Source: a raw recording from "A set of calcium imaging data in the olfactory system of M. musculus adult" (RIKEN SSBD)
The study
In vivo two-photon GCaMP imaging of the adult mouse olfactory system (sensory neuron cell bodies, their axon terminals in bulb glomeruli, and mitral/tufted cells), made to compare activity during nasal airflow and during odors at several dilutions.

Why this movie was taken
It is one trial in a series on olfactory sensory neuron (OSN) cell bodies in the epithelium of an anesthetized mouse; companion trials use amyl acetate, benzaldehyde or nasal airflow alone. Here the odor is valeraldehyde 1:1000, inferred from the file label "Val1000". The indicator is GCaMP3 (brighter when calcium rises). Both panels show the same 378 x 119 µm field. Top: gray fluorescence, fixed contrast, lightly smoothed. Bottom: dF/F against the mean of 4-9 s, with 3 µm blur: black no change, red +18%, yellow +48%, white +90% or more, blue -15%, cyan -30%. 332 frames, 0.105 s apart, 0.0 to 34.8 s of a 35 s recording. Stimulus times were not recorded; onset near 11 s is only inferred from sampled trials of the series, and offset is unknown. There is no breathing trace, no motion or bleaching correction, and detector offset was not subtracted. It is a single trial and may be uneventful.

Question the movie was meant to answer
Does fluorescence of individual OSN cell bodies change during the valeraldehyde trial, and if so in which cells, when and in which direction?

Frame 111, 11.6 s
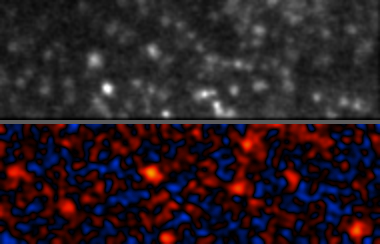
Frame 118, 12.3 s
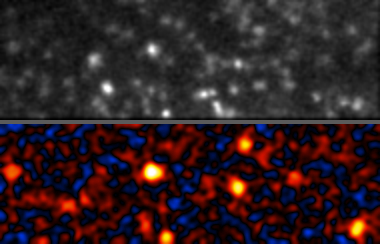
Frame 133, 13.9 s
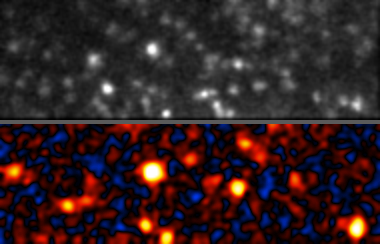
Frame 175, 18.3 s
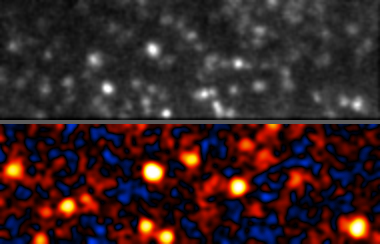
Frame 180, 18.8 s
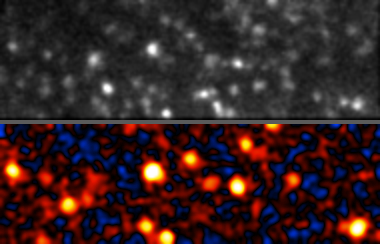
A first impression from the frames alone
The field-wide airflow rise reported in the companion trial is not evident with valeraldehyde. Seen: during the plateau most neighbouring somata and the brightest resting cell stay near baseline around a sparse set of strong responders. From the notes: airflow alone raised almost every soma by about 5-35%, peaking near 20 s. Inference: if the same airflow was delivered here, the widespread rise should underlie the odor responses, yet most cells barely change. Valeraldehyde might suppress airflow-driven or basal activity in nonresponders, so inhibition would appear as a missing rise rather than a fall below baseline. Known: odor inhibition and antagonism occur at receptors of mouse sensory neurons, and these neurons can respond to airflow mechanically. Different airflow, anesthesia, drift or trial order could equally explain it.

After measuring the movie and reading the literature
Odor trials lack the airflow trial's pulse signature
Most smell neurons that brighten during pulsed nasal airflow stay nearly flat in the valeraldehyde trial, but the odor trials also lack the start-up jolt and 2-per-second pulsing of the airflow trial, so the simplest reading, which the files cannot prove, is that those air pulses were not given with the odor.

The decisive experiment is missing: no trial delivers the same measured airflow with and without odor, no stimulus or breathing trace exists, and there is one trial per stimulus. What follows is a comparison of four single movies.

Olfactory sensory neurons can respond to moving air as well as odor. The first reader noticed that the broad brightening seen with airflow is missing with valeraldehyde, and asked whether the odor suppresses it.

The observation holds. In aligned movies, 62 of 62 cell bodies rose more than 5% with airflow but only 24 of 62 with valeraldehyde. Airflow gave the larger change in 51 of 62 overall, the exceptions being cells that valeraldehyde excites, and in 47 of 47 cells chosen for a weak valeraldehyde response (46 of 47 after background subtraction). The absence is partial: background between cells rose about half as much as with airflow. Drift and display do not explain the gap.

The suppression reading needs the same airflow in both trials, and the available evidence goes against that. In the airflow movie the field steps up by 13% in one frame at 10.71 s with a 0.3-pixel jolt, slides half a pixel, and pulses at 2.0 Hz. In 3 of 3 odor movies the step, slide and rhythm are absent; injected pulsing at 20% of the airflow size would have been detected at every phase tested, but 10% usually would not in valeraldehyde. Odor responses begin later and smoothly. That an odor cannot stop air pulses from moving tissue is inference, and steady or weak flow is not excluded.

Measurements that lean the other way: two bright cells fell below baseline in both amyl acetate and benzaldehyde, and a third in benzaldehyde, so some odor inhibition may be present in those trials; none of 62 fell with valeraldehyde. Also, the airflow rise resembles a scaled copy of the resting image (r 0.985), so part of it could be optical, though time courses differ between cells.

I judge that the pulsed flow was absent from the odor trials (about 85%); suppression of an airflow response is about 5%. Cause is untested either way.

The probable source, Iwata et al. 2017, could not be opened. The nearest paper read, PMC7335155, images the same cells with odors in a constant stream and studies mixture antagonism. Airflow responses of these neurons' axons are already cited as known. Nothing biological is left as new; the lesson is that airflow and odor trials in this series are not matched and should not be subtracted.

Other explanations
(1) Odor suppression of an airflow response (the finder's hypothesis). For: odor inhibition is published; below-baseline falls exist in the other odor trials: 2/62 somata at z<-3 in amyl acetate and 3/62 in benzaldehyde, including the brightest cell (-1.5%, -0.9%) and a bright cell at y94 x204 (-3.6%, -6.1%, gray display units without offset). Against: in the valeraldehyde trial 0/62 fall; the mechanical signs of the pulses are absent too; among the 47 nonresponders cells with larger airflow rises have slightly larger, not smaller, valeraldehyde changes (rho 0.36), although shared focus or background could cause that. About 5%. (2) Same flow delivered, but trial order, anesthesia or adaptation removed the response. For: single trials, 2.5-11 px offsets between trials. Against: no jolt or rhythm in 3/3 odor movies, while odor responders respond strongly. About 7%. (3) The airflow rise is partly optical or motion-related (can coexist with any of these). For: the plateau image is close to a scaled copy of baseline (r 0.985, slope 1.26); tissue shifts 0.5 px; the 10.8 s spike is strongest in dim background. Against: sharpness hardly changes (about 0.407 to 0.404); rise and decay differ between somata and gains are reproducible within the trial (split-half r 0.86), though a stable optical shift could also give reproducible gains. About 30% that it contributes materially. (4) Offset, display or drift error in the valeraldehyde movie: under 3%, since panel and gray image agree (r 0.99) and drift is under 0.4 px.

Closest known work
Nearest paper opened: PMC7335155: OSN somata in anesthetized, freely breathing mice, constant 100 mL/min carrier with odor injected into it, valeraldehyde in the panel, thinned bone; same tissue and method. It tests antagonism in odor mixtures and says inhibition is harder to detect in somata than glomeruli; it does not compare airflow with odor. Also opened: PMC13116878, which cites earlier work (Carey 2009, Iwata 2017) for airflow responses in about 50% of OSN glomeruli and Connelly 2015 on receptor-dependent mechanosensitivity; it images glomerular basal activity. PMC9354957: OSN somata, warns that bone damage alters pressure and mechanosensory properties. PMC7378796: respiration-locked OSN signals. PMC8260259 was not open. Iwata 2017 and Inagaki 2020 are known only by title and citation. Left as new: nothing biological; only the practical point that these airflow and odor trials are not matched.

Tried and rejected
Gain and offset differences between movies (slopes 0.91-1.07), drift and focus, cut-off choice and local background do not remove the contrast. Excerpting and rendering: the files are 8-bit, lightly smoothed, gamma-coded renderings at 0.105 s per frame, perhaps averaged from faster raw frames (the record mentions about 28 Hz strips). 2 Hz is well below the 4.8 Hz limit and is seen clearly in the airflow movie rendered the same way, so averaging does not hide it in the odor movies; faster pulsing would be hidden or aliased. Detector offset was not subtracted, so dF/F sizes are underestimates. Correction to my first draft: it described one falling cell as beside an image edge-like displaced cluster, which I had not tested; and it understated the falls in amyl acetate and benzaldehyde. Mean traces for 'nonresponders' in a check are raised in amyl acetate and benzaldehyde by a few cells that respond to those odors, so medians are used.

